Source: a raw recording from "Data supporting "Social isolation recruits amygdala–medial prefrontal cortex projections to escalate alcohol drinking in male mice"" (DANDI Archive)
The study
The authors image neurons of the basolateral amygdala (BLA) or medial prefrontal cortex in male mice before or during social isolation, in drinking and resident-intruder tasks, and ask how isolation and the amygdala-prefrontal pathway affect alcohol drinking and neural responses to alcohol and social contact.

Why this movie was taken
It is one of many resident-intruder recordings, made before and after isolation, with and without stimulation. Freely moving C57BL/6J male M1-2, after 14 days of isolation, is in its home cage with an unfamiliar juvenile, added roughly 70 s before the clip and present throughout. Prelimbic cortex is imaged by one-photon miniscope through a GRIN lens; GCaMP7f brightens when neurons are active. Chrimson-expressing BLA axon terminals there receive 20 Hz red light; by the protocol the whole clip lies within the 5-min stimulation period. Left: background-filtered fluorescence. Right: rise above each pixel's 25th percentile in this clip (a difference, not dF/F). 200 frames, 0-59.7 s, about 0.3 s apart, each averaging 3 raw frames. Motion and bleaching uncorrected; contact times not stored; no behaviour view or unstimulated period; scale unknown.

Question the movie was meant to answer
Does prelimbic activity change over this minute of juvenile presence and terminal stimulation, and if so where, when and in which direction?

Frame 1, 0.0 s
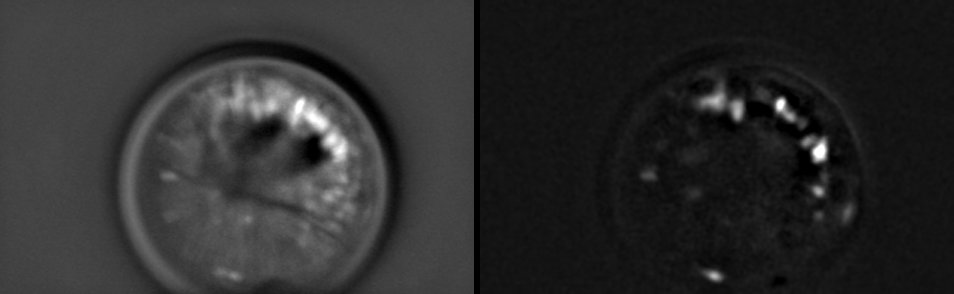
The prelimbic cortex under this lens is a recurrent network of excitatory pyramidal cells restrained by local interneurons, and amygdala axons feed into it. In other work, BLA axons release glutamate onto both pyramidal cells and interneurons, so driving them can excite some prelimbic neurons directly while silencing others through feedforward inhibition. Here red light drives Chrimson-expressing BLA terminals at 20 Hz while a mouse isolated for 14 days shares its cage with a juvenile, which probably supplies smell, touch and arousal signals of its own. Spikes admit calcium, and GCaMP7f reports that rise, outlasting the spikes by a fraction of a second or more.

At the outset, activity is sparse and uneven. A minority of neurons stand well above their own low level for this minute, mostly in clusters along one arc of the lens margin, with a few isolated cells elsewhere, including one group near the opposite margin. The tissue between, crossed by a thin dark blood vessel, is near its low level. Dark surrounds beside bright cells may come from background filtering, so they are not evidence of inhibition. Because light and juvenile are already present, this frame cannot say which of them, if either, recruited these cells.

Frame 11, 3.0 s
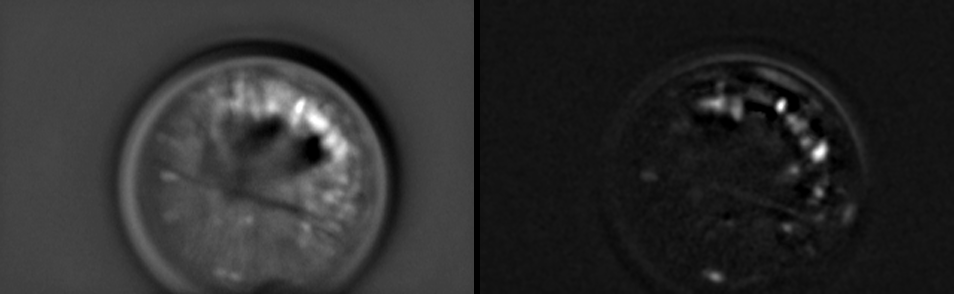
The prelimbic ensemble from the first frame stays above its low level for these three seconds, with no field-wide recruitment or shutdown, but much of it is already winding down. The brightest margin cell loses more than a quarter of its rise, hidden at first because the display is at its limit there. The isolated cell across the field and the group at the opposite margin sink smoothly by a third or so, and the cluster at one end of the arc fades too, while the arc's other bright cell holds. In fly visual neurons jGCaMP7f signal halves in about 0.3 s (PMC10060165), so declines this slow probably combine slow calcium clearance with firing that tapers off. A few seconds' persistence is therefore not proof of continued spiking, and bleaching may add a little.

Fainter spots emerge inside the arc and just beyond the vessel. The one inside the arc waxes and wanes with small tissue movements and is doubtful. The one beyond the vessel steps up at about 2 s and remains when that movement is allowed for, so it is probably a neuron starting to fire. Nothing here separates terminal stimulation from juvenile contact.

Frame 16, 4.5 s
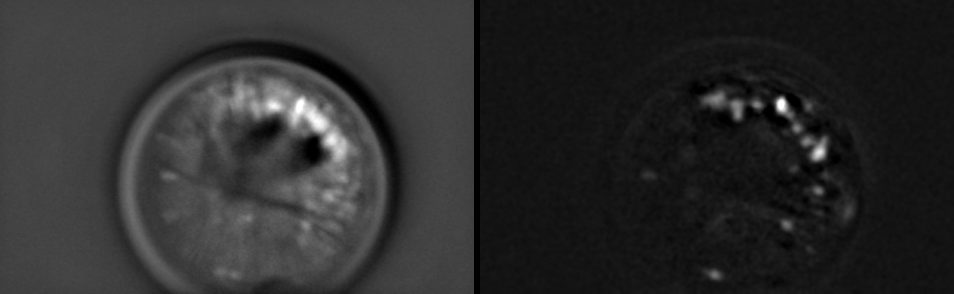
Most of the same prelimbic ensemble remains elevated, with no synchronous re-triggering across the field; slowly falling calcium could account for much of that persistence. The local changes are in the arc. A previously quiet gap between its two groups gains a faint spot from about 3.6-3.9 s, clear by 4.5 s, while the bright cell beside it grows somewhat stronger and broader. Between that cell and the arc's other bright cell, a third site, low at the start, has also climbed. These may be neurons joining the active set, adding spikes faster than calcium is cleared. Shared amygdala input or local recurrent excitation could do this, but so could the juvenile's cues. The cell that was brightest at the start keeps losing signal.

The faint spot inside the arc instead weakens and returns with the lens-rim signal, then nearly vanishes as the rim fades. That strengthens the brain-movement explanation for it. The gap spot does not follow the rim in this way, being absent at 3.3 s when the rim is also weak, which favours real activity, though a sideways shift beside so bright a cell remains possible.

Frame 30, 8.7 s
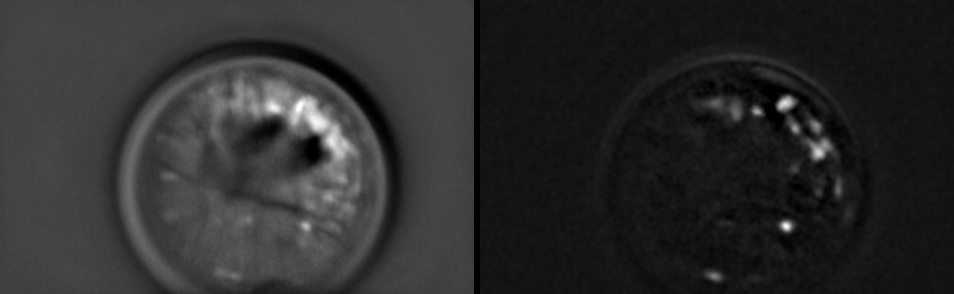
The active set is changing membership while overall activity stays sparse, which suggests individual neurons altering their firing rather than one network-wide response. The clearest change is a handover beginning in the arc. Beside the cell that leads there, a close neighbour on its outer side starts to rise at about 6 s and nearly equals it by 8.7 s. The bright spot seems to change outline, but its peak travels most of a cell width, many times the tissue's movement, so two neurons are involved.

The gap neuron brightens by 5.1-6.0 s, stays clear at 6.6-7.2 s when the rim is weak, then declines. The neuron beyond the vessel jumps by 5.1 s and again near 8 s, each jump probably new spiking. The opposite-margin cell, fading until then, nearly doubles within half a second at about 7 s. Meanwhile the cluster at one end of the arc fades and the isolated cell across the field nears its low level.

A spot on the outer side of the arc grows from about 7.5 s and is already clear at 8.4 s, when the rim is weak, so it too is probably a neuron. Steady 20 Hz input could meet different inhibition or excitability in each cell; changing juvenile cues remain another explanation.

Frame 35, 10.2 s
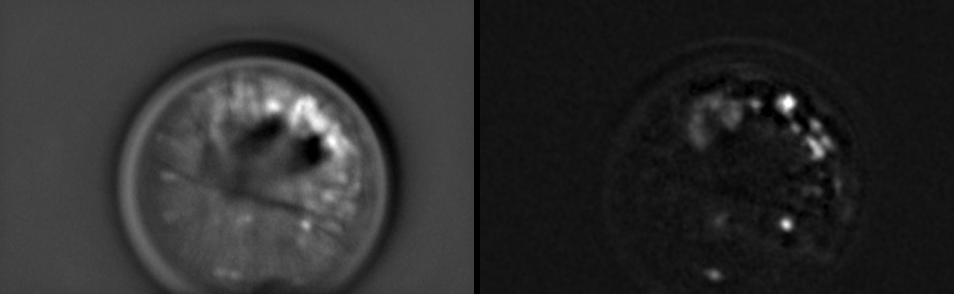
The end of the arc that had been fading now recovers, and signal spreads beyond it. From 9.0 s the existing cluster brightens and broadens; by 9.3 s a diffuse, curved extension appears beside it, persisting to 10.2 s. Its blurred form suggests out-of-focus neurons or GCaMP-filled dendrites and axons more than a single cell body. Local synaptic drive could raise calcium across such a patch, but a slight focus or tissue shift could expose the same shape. The extension grows while the lens-rim signal weakens, so it doesn't simply track the rim, though that doesn't exclude movement. If the cluster's rebound is neural, bleaching alone cannot explain its earlier decline.

Elsewhere in the arc the handover completes: the neighbour of the former leader keeps climbing and becomes the strongest cell, which is why the spot looks brighter and more compact. The second bright patch also regains signal, with its peak shifted toward the first, probably as a close neighbour there fires. The gap neuron dims further, the neuron beyond the vessel stays elevated, and a faint spot emerges across the vessel but remains uncertain. These local, opposing changes suggest redistributed activity rather than general recruitment; neither amygdala stimulation nor the juvenile can be singled out.

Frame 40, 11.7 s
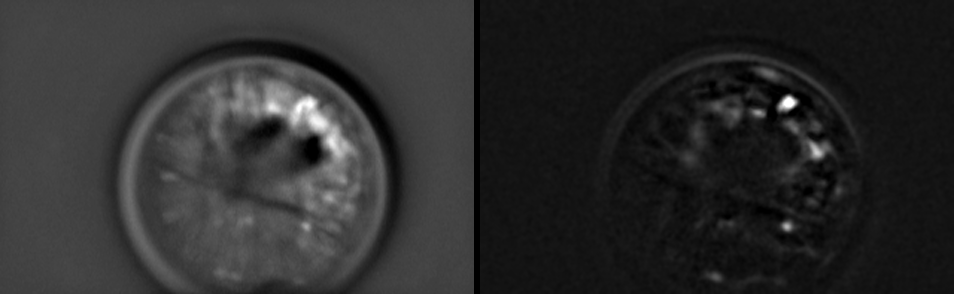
Part of the active prelimbic set is winding down while its strongest member still climbs. The diffuse extension of the arc and the neuron beyond the vessel both lose signal over about a second. Both are already dimmer at 11.4 s, when the lens-rim signal is about as weak as at 10.2 s, so movement is a poor explanation and reduced firing, with calcium being cleared, is likelier. The arc's new leader keeps gaining signal through 11.7 s, partly hidden because the display is at its limit there, so it is probably still spiking. Nominally steady 20 Hz input alone would not predict this divergence; local inhibition, adaptation or changing juvenile cues could contribute.

A faint patch appears just beyond the extension's fading end from 10.8 s and persists at 11.4 s, possibly a newly active neuron. At 11.7 s the rim, vessel and many cell edges sharpen together, indicating tissue movement, so new spots there are not recruitment. The leader's outline also stretches and rounds with the rim, but its steady climb does not follow those brief shifts.

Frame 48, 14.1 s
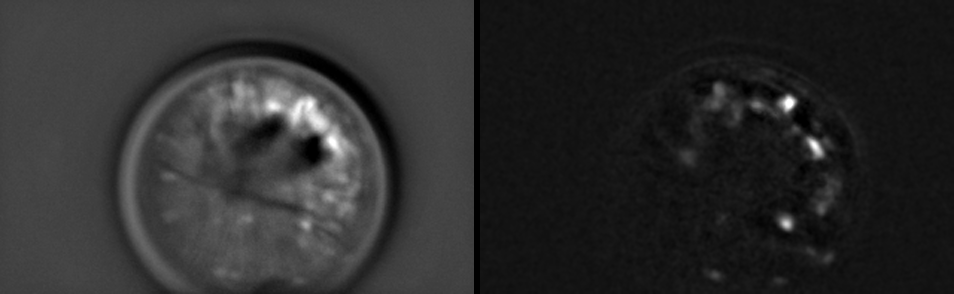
The margin ensemble is recruiting again at several sites while its brightest member stays active. Between the arc's second bright cell and the neuron beyond the vessel, a diffuse patch emerges around 12.6-12.9 s and strengthens to 14.1 s. This gradual rise suggests repeated spiking, with calcium accumulating in several out-of-focus neurons or their processes. The neuron beyond the vessel, dim at 11.7 s, recovers mainly after 13.2 s, and the second bright cell strengthens over the same period. At the opposite end of the arc, a distinct spot appears by 12.9 s and persists, probably a newly active neuron.

The sharp tissue edges of 11.7 s are largely gone by 12.0 s, and the gains continue as the rim fades by 14.1 s, so movement does not readily explain them all. The faint patch past the extension strengthens to about 12.3-13.2 s and has only begun to sink by 14.1 s, which favours real activity there. Meanwhile, the weak signal between the two brightest cells dims. Shared input could promote the partly overlapping rises, but amygdala drive and juvenile cues remain inseparable.

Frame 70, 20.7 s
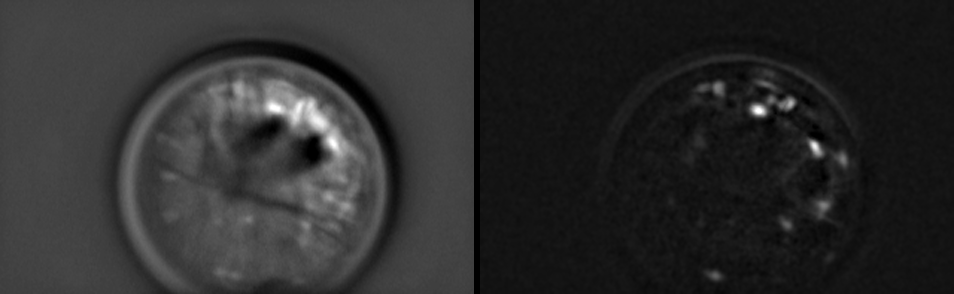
Activity passes from one margin neuron to a close neighbour, while the field as a whole stays sparse. The arc's brightest cell dims smoothly from about 15 s; by 20.7 s it and the adjacent former leader show as separate, weaker spots, so it seems to break up. On its inner side, a neuron barely visible at 17.4 s rises to become the strongest by 20.7 s, close to the earlier gap neuron and possibly the same cell. That climb over about three seconds suggests repeated spiking that loads calcium faster than it is cleared. The second bright cell stays high in almost the same place and the rim signal changes little after 17.4 s, so movement poorly explains the rise.

The set is also joined elsewhere. The new spot at the arc's far end doubles at about 16.5-17.1 s, the opposite-margin cell jumps at about 16 s and then fades, and near the vessel a site brightens at about 18.3 s. The neuron beyond the vessel and the patch past the extension fade. Local inhibition or adaptation could produce such opposing changes under steady 20 Hz input, as could changing juvenile cues.

A streak outside the arc strengthens from about 16 to 19 s, too gradually to follow the brief shift near 17 s, so it may be an out-of-focus cell. An outer-margin spot grows by 20.7 s but is too recent to call recruitment.

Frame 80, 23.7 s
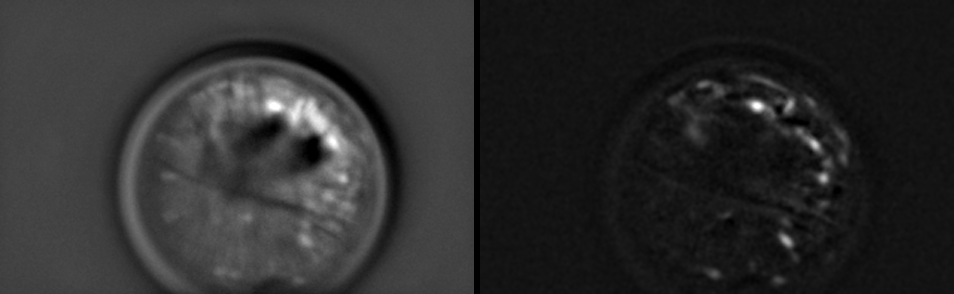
Activity is extending along the margin and across the vessel, with neighbouring cells joining one after another while the inner-arc neuron stays strong. A neuron just past the second bright cell emerges from 21.3 s; a separate spot farther along appears by 22.8 s and becomes the brighter of the two by 23.7 s. Beyond the vessel, a cell becomes visible by 21.6 s, is bright by 22.2 s and stays high, so a strong burst or repeated spiking is likely. The weak spot beside it, nearer the vessel, is the earlier neuron from that area, still fading and separately visible, so the bright one is a different cell and not one cell shifting. The diffuse patch between these groups fades meanwhile.

Local excitation could pass activity between neighbours, but each could equally be crossing threshold independently under amygdala input or juvenile cues. At 23.7 s the vessel and many edges sharpen together, indicating renewed tissue movement, so the continuous-looking arc is not mass recruitment. Both new sites beyond the second bright cell, and the cell across the vessel, were already present at 23.1 s, when that sharpening was weaker.

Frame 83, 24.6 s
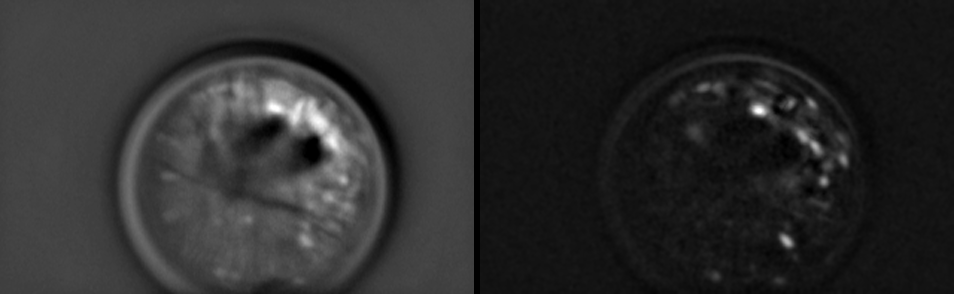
The margin ensemble is largely holding its activity rather than spreading further. The inner-arc neuron and the cell across the vessel stay bright throughout, and both recruits past the second bright cell remain separately visible after the vessel's sharp outline disappears by 24.3 s. That supports real activity at these sites, although calcium here falls so slowly that less than a second of brightness does not show they are still spiking. The farther recruit dims somewhat by 24.6 s and may already be firing less.

Beside the second bright cell, its inner neighbour gains signal until the two are nearly equal by 24.3-24.6 s. This could be another neuron increasing its firing under shared input, but the tissue is still shifting: the lens rim strengthens over the same frames, while the inner-arc neuron loses its tail. The mottled ring where the arc's former brightest cell lies, the stronger outer spot and the fainter opposite-margin cells are therefore weak evidence for altered firing.

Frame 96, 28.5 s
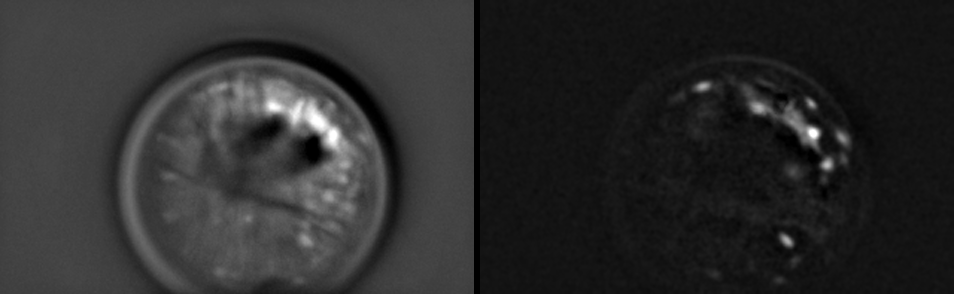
Activity is concentrating in the middle of the margin ensemble as the inner-arc neuron winds down. Around the second bright cell, the nearly equal pair broadens into one patch by 25.8-26.4 s; a compact source stands out on its outer side by 27.3 s and is the strongest signal by 27.9-28.5 s. Several adjacent neurons are probably spiking together, with one taking the lead. A diffuse band also grows back toward the arc's former brightest cell, perhaps out-of-focus cells or GCaMP-filled processes.

Past this group, the nearer recruit brightens sharply between 26.4 and 27.3 s while the farther one fades. Both remain separately visible and the rim is not strengthening, so movement alone is a poor explanation, though a focus shift could add to the band. Local excitation could link these neighbours while inhibition or adaptation quiets others, but amygdala drive and juvenile cues remain inseparable.

Other cells join within the same couple of seconds. The cell across the vessel brightens again at about 26.4 s, a second bout of spiking, and a cell at the arc's far end rises from about 26.7 to 28.5 s. The opposite-margin cells and the faint patch beyond the arc's end fade, so this is not general recruitment.

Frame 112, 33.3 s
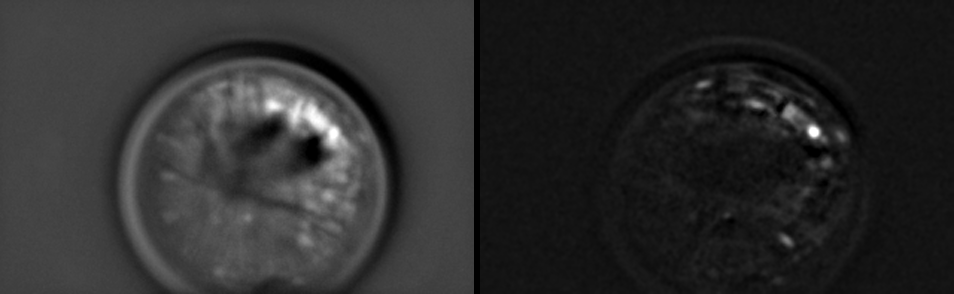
Activity is narrowing onto one dominant neuron while most of its partners wind down. The compact source beside the second bright cell strengthens to about 30.9 s and then holds through 33.3 s. Neighbours that stop gaining lose half or more of their rise within about five seconds, so a signal that keeps climbing and then holds is probably renewed by repeated firing. The adjoining patch also persists, consistent with nearby neurons or processes remaining active.

Elsewhere the inner-arc neuron, the outer spot and the nearer recruit dim over several seconds, already clear at 31.8-32.4 s when the rim is weak. A site just inside that recruit appears by 30.0 s but weakens from 30.9 s, perhaps a short bout of firing. The cell across the vessel stays bright to about 31.8 s, helped by a small renewed rise near 30.6 s, then fades. Adaptation or local inhibition could silence these cells while recurrent excitation sustains the leader, under amygdala input or juvenile cues.

At 33.3 s, new streaks appear with a stronger rim, so the inner-arc neuron's sharper outline there is probably movement, not renewed firing.

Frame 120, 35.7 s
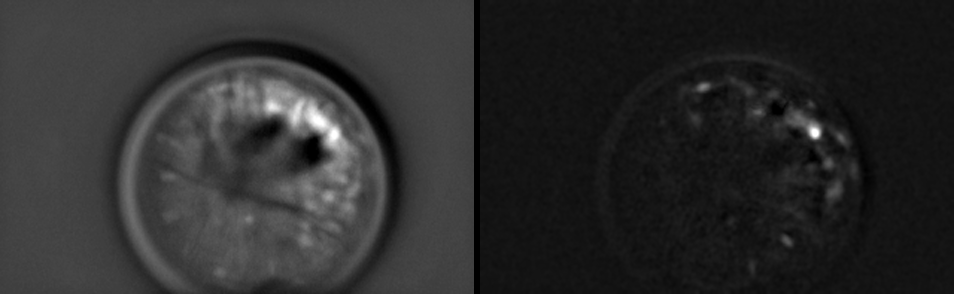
The dominant neuron keeps its calcium high while the tissue around it shifts, so the prelimbic set still rests on one persistent site. It stays bright whether the streaks along the arc are strong (33.3-34.8 s) or largely gone (35.4-35.7 s), so this signal doesn't depend on the movement and is probably renewed by repeated spiking. The adjoining patch also persists but is dimmer by 35.7 s, perhaps as neighbouring cells or processes fire less.

The inner-arc neuron's sharper outline holds to 34.8 s, then collapses to a weak, mottled remnant as the streaks vanish, which strengthens the view that movement, not renewed firing, produced it. A spot inside the arc's far end, visible from 34.2 s, weakens in the same step and is equally doubtful.

Toward the vessel, a diffuse marginal patch stands out at 35.4-35.7 s. It began to rise at about 34.2 s, before the tissue settled, and climbs smoothly through that step, so one or more neurons there are probably firing; whether amygdala input or juvenile cues recruit them is unknown.

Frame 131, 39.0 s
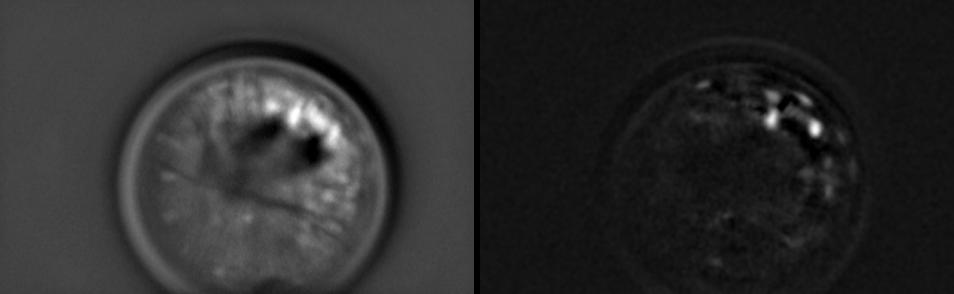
Activity spreads back toward the middle of the arc while the dominant site gains fresh calcium. That site brightens again to about 38 s and becomes elongated, its peak moving slightly outward, so an overlapping neighbour may be firing too. Beside the inner-arc neuron's faint remnant, on the side facing the dominant cell, a compact source is weakly visible by 37.8 s, clearer at 38.4 s and nearly as bright as the leader at 39.0 s. A climb over more than a second fits repeated spiking. Both spots are separately visible at 37.8-38.4 s, and their spacing exceeds the leader's small displacement, so this is probably a neighbour, not the old cell sliding. The rim and tissue edges shift strongly by 39.0 s, however, so the final brightness and the spots on its outer side are less secure.

Inside the margin toward the vessel, a site jumps at about 37.8 s and sinks again by 39.0 s, perhaps a brief burst. The patch joining the leader, the marginal patch toward the vessel and the cell across it all fade, the last two somewhat dimmer. Firing may be falling there through adaptation or local inhibition, though movement contributes. Neither steady amygdala stimulation nor the juvenile can be credited with this local turnover.

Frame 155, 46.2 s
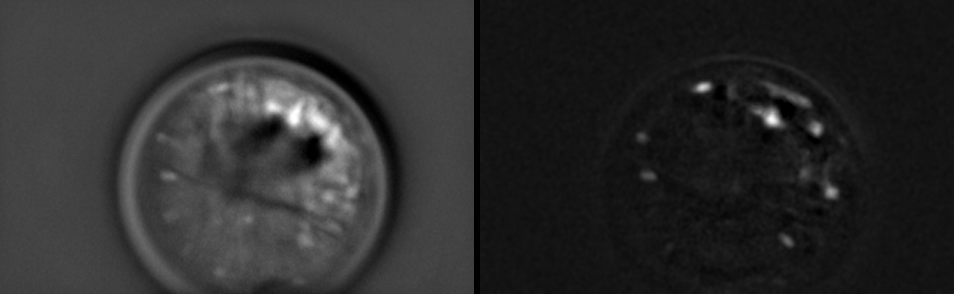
Activity is passing from the former dominant site to its neighbour, while cells far apart in the prelimbic field join in. The source that emerged before 39.0 s becomes the strongest by 40.2 s, peaks around 41-42 s and stays high to 45.0 s, supporting a separate neuron that fires repeatedly. The former leader's spot dims to about 40.5 s, then brightens at 41-42 s with its peak displaced by about a third of its width, before dimming. The cell across the vessel shows no such displacement, so an overlapping neighbour is probably firing as the old leader falls silent.

The cell across the vessel rises abruptly at about 39.9 s and fades by 46.2 s, one further bout of spiking. At the arc's far end a cell climbs steadily from 41.4 s. On the opposite side of the field the isolated cell last active at the start returns at about 43 s, and a second rises at about 44 s. These staggered, sustained rises occur while the rim is fairly weak, so they look neural. Their different onsets argue against one synchronous response to terminal stimulation, though amygdala input or juvenile cues could still favour each.

The streak outside the arc grows at about 41-44 s and then fades slowly, as the cells do, so it may be out-of-focus neurons or processes. The leader's new tail and the marginal spot near the vessel at 46.2 s are too recent to interpret.

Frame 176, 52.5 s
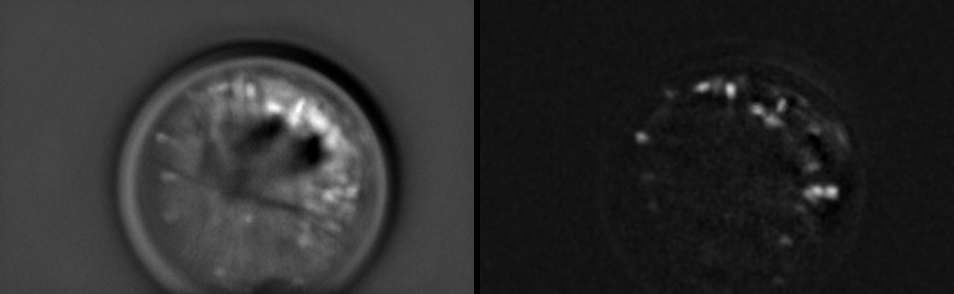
Firing is spreading across small groups of neighbouring neurons rather than resting on one leader. The leader's tail resolves by 47.4-48.3 s into a separate source, at the inner-arc neuron's site and probably that cell firing again; it overtakes the leader by 50.4 s as the leader loses calcium signal, and both are dimmer by 52.5 s. The former dominant site continues to fade.

Near the vessel, the marginal spot proves persistent and gains an inner neighbour from 48.3 s. That neighbour is brighter at 49.2-50.4 s; then the first spot fires again and the two nearly equalise by 52.5 s, as a third source appears just inside them. All keep their places, so a displaced cell is unlikely; repeated spiking under shared local or amygdala input would fit. The cell across the vessel has another bout, rising at about 47.4-48.3 s before fading. On the opposite side, one cell sinks until about 50.4 s and then rises sharply, while its neighbour fades.

The short bar beside the leader grows at about 50-52 s at the site of an arc cell that was bright in the first seconds, so that neuron is probably active again. A far-end spot rises at about 51-52.5 s and is also likely to be a neuron. The streak outside the arc fades after 48.3 s. These opposing time courses don't separate terminal stimulation from juvenile cues.

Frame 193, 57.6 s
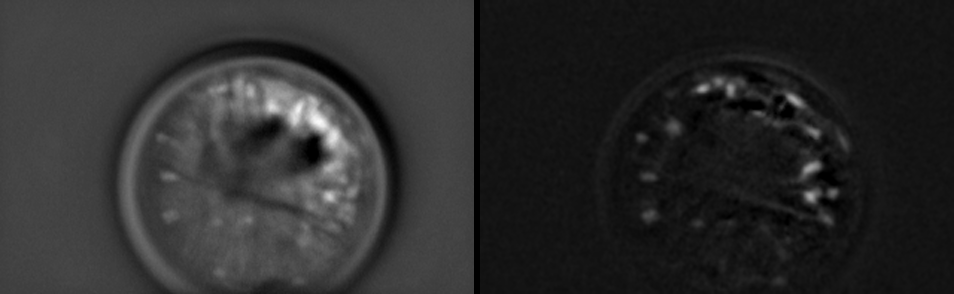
Firing is leaving the middle of the arc and shifting toward the vessel and the arc's ends. The two neurons that had shared the lead dim together and are mere remnants by 55.8-57.6 s. Tissue shifts at 55.2 s, but they don't recover at 56.7 s when the rim weakens, so reduced firing with calcium clearance is likely, though displacement may add to the loss.

Near the vessel, the innermost of three neighbours peaks at about 53.4 s and stays bright while the two outer ones fade, so the group's lead moves inward. A patch on their arc side strengthens from 55.8 s, probably through renewed spiking. On the opposite side, the recently risen cell sinks again as its neighbour recovers by 54.3-55.8 s. Such alternation fits local inhibition or adaptation, but independent bouts are equally possible under amygdala input or juvenile cues.

The outer streak returns near the 55.2 s shift but keeps growing to about 56.7 s, after that shift has passed, so real activity in out-of-focus cells is possible. At 57.6 s the vessel and many edges sharpen together, making most of the additional opposite-margin spots uncertain; one of them has been climbing steadily since about 56.7 s and is likelier to be a neuron.

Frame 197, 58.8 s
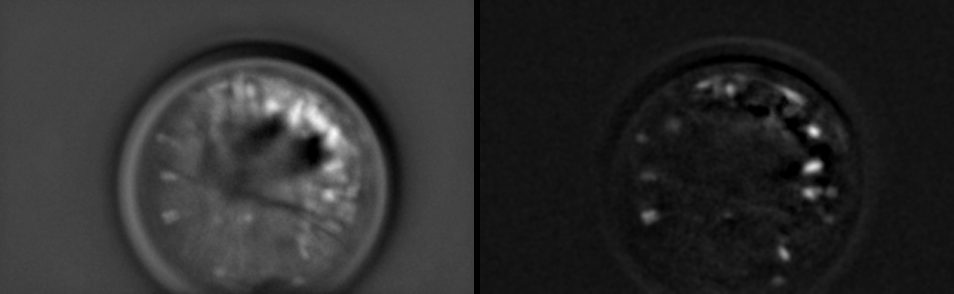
Firing is building in a few separate neurons on the vessel side of the lens, continuing the move away from the middle of the arc. The patch on the arc side of the inner vessel-side neuron brightens and resolves into a compact source, probably one cell spiking repeatedly, close to a site that was briefly active around 30 s. Another source farther along the arc climbs to become almost as bright. It lies at the site of the neuron that dominated from about 28 s, so that cell is probably firing again after a long silence. Across the vessel, a cell emerges by 58.2 s and strengthens to 58.8 s; it lies farther from the vessel than the two seen there before, so it is a third neuron. All three are rising by 58.2-58.5 s, while the vessel's sharp outline fades, so reduced movement would not obviously create them; the strong rim shift at 58.8 s makes their final brightness less certain.

Most opposite-margin spots dim as the vessel outline softens, so their brightness at 57.6 s was probably partly displacement. One cell there instead keeps climbing, as a newly recruited neuron would. The overlapping rises could reflect shared amygdala or juvenile-related drive, or coincident independent bouts.

